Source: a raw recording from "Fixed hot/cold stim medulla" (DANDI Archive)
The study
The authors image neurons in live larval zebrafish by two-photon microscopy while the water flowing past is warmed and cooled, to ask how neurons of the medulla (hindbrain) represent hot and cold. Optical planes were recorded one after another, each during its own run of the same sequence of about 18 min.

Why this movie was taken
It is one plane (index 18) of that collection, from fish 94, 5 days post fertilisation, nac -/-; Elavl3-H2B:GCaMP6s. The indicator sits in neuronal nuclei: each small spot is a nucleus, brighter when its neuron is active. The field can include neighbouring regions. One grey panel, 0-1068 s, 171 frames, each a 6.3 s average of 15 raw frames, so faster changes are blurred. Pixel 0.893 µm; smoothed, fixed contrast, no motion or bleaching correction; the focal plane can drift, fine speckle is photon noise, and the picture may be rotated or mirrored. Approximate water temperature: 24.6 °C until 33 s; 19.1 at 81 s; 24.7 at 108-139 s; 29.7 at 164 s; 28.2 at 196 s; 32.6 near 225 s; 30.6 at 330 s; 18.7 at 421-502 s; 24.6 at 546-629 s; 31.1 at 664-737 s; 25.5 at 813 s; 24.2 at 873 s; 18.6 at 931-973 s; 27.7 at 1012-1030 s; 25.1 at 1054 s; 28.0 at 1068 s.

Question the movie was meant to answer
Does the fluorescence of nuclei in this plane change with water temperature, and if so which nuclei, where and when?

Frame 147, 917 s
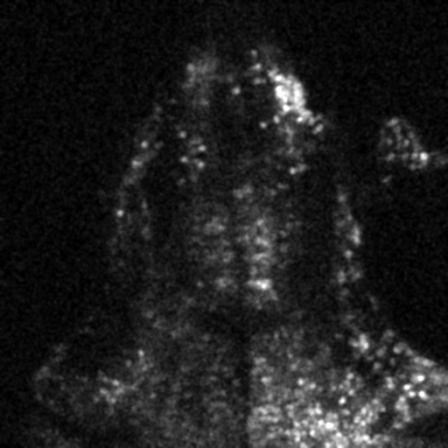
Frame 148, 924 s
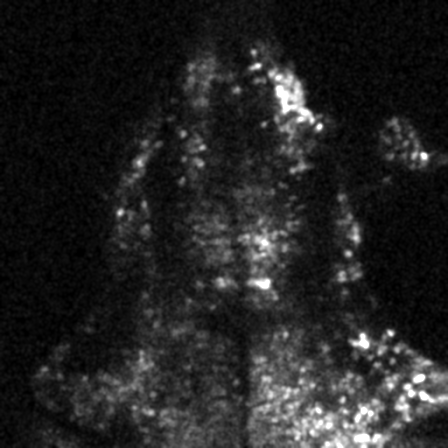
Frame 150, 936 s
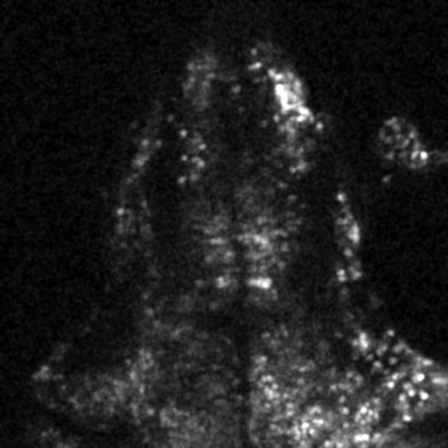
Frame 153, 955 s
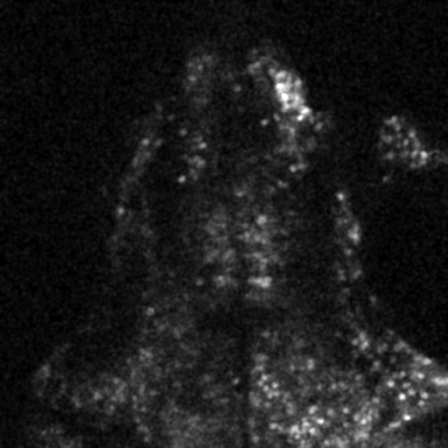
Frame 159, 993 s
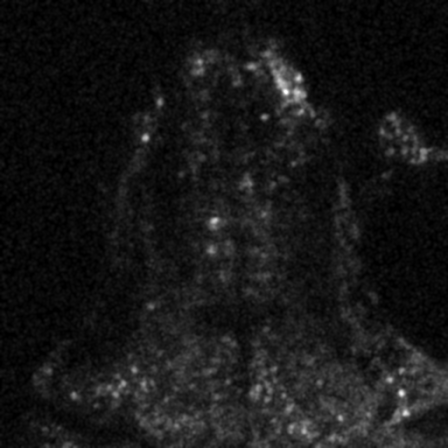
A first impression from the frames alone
The midline cold response seems to split into a broad transient patch and a compact, longer-lasting bar. At 924 s both the broad patch and the compact bar are bright. By 942-974 s the patch has thinned to scattered nuclei, while the bar stays crisp, regains about a quarter by 973 s in steady 18.6 °C water, and disappears on rewarming by 986-993 s. Neighbouring groups reporting falling temperature and lasting cold would look like this. The split is weaker in the second hold, where patch and bar look similarly bright at 484-515 s, so it is a hypothesis. The late regain in constant cold is not simple adaptation and is not explained.

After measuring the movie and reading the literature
Mixed fading and lasting cold responses near midline
When the water is cooled, 25 strongly responding spots near the midline of one fish's hindbrain each fade by a repeatable amount during the cold, but fading and lasting spots are mixed together rather than split into a broad patch and a compact bar.

No test available here can show what causes the fading. There is no calcium-insensitive marker and no tail recording, and the model test that could be run went against rate-of-change coding: fitted on one cooling and scored on the next, cold level alone was best in 22 of 25 spots, and in the reverse direction no model predicted well.

What is seen is simpler. Cooling brightens nuclei on both sides of the hindbrain midline in all three coolings. The first reader saw a patch that fades and a bar that lasts. Right-side averages lean that way in the third cold, 0.43 against 0.59 of peak, but on the left both keep 0.55, and the right bar's peak is clipped by the display. Spot by spot, five bar and twenty patch spots do not differ detectably (p = 0.29 and 0.43). The bar's median is higher both times, so a modest difference remains possible. The patch looks thinned because it holds both kinds: seven of 25 spots fade strongly in both coolings, all in the patch, and six last in both, five of them in the patch.

The firmest result is that the fading of a spot in cold 2 predicts its fading in cold 3, rho 0.92 in 25 spots. It holds in 21 unclipped spots and in 20 well-separated ones, with three other baselines, and with wider apertures. Absolute ratios do change: 18 of 25 are higher in the third cold. Focus drift locked to temperature is the main threat. Patterns compared at matched sideways offset still differ between peak and late cold, but depth itself was not measured.

The bar's late rise is present (+28%) but not special. Thirteen of 20 patch spots and two of five bar spots rise; in the second hold, eleven and one. Drift or a shared state could produce it.

Six-second averaging and smoothing could merge neighbouring nuclei and blur bursts, so some intermediate values may be mixtures; they do not readily explain repeatability in separated spots.

A tendency for lasting spots to lie nearer the midline appears on the right (n = 19) and not on the left (n = 6).

Other planes cannot test bar and patch. Weaker repeatability appears in four of five movies and fails in one.

No source paper was found. Transient and sustained thermal responses are known in mouse cortex and Drosophila, so at most this is a new setting for a known kind of response.

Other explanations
1. Focus or position drift with temperature, repeating each cycle. For: the field moves several pixels and depth is unmeasured; a cycle-locked drift would also repeat. Against: cold 1 peak (offset -0.3 px) resembles the cold 2 and 3 peaks (-2.3, -1.6; r 0.95, 0.96) more than late cold 3 (-0.2; r 0.76). With offset-matched frames, late cold 3 over peak cold 1 still ranges 0.06-2.52 and follows the cold 2 ratio, rho 0.71, n = 24, though this also carries cold 1 amplitude differences. Vertical offset is only a proxy for depth. About 0.15 as main cause of the fading differences; about 0.4 as a contributor to the late rise.
2. Two spatial groups. For: bar medians higher in both coolings, 0 of 7 strong faders in the bar. Against: left side equal in the third cold, clipping, p = 0.29 and 0.43, 5 of 6 lasting spots in the patch. About 0.15.
3. Shared fluctuation such as swimming or state. For: common dip near 69 s; late rise in many spots. Against as full account: fading is spot-specific. About 0.5 for the late rise.
4. Direct temperature effect on GCaMP. Neighbours at one temperature differ six-fold in late/peak ratio. Under 0.05 for the differences.

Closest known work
PMC9946826 (passages opened), nearest: mouse cortex, transient and sustained cool-responding neurons, measured by an end-over-peak duration index much like mine. Same: mixed temporal types under cooling. Differs: mouse, seconds-long fast stimuli, bimodal. 
PMC10624821 (passages opened): Drosophila ON neurons track rate of change, alongside non-adapting neurons whose firing scales with absolute temperature in the cold range. Same: adapting and non-adapting types. Differs: insect, direction-independent ON cells, and rate tracking, which my held-out test does not support here.
PMC9840631 (searched for 'temperature' and 'cold'): zebrafish chemosensory platform, temperature only controlled.
Left as new: only the setting, with graded minutes-long fading in larval zebrafish hindbrain that ranks the same in two coolings.

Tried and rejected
Rejected: a bar-specific late rise; aperture, clipping, baseline choice and overlap of neighbours as sources of the repeatability; brighter spots simply lasting longer (rho -0.13, p = 0.53). Withdrawn: level-plus-rate mixture as supported, after held-out tests; a both-sided midline gradient. 

Averaging and excerpting: 6.3 s averages hide bursts and sharp onsets, and 1.3 px smoothing mixes neighbours and depth, so a spot may hold more than one nucleus; some 'graded' values may be such mixtures. They would not by themselves make ratios repeat in well-spaced spots. Spots were chosen on average images from all coolings, with a cut on cold 3 peak size, so they favour repeatable responders. Registration failed once in a check and was rewritten in a check.

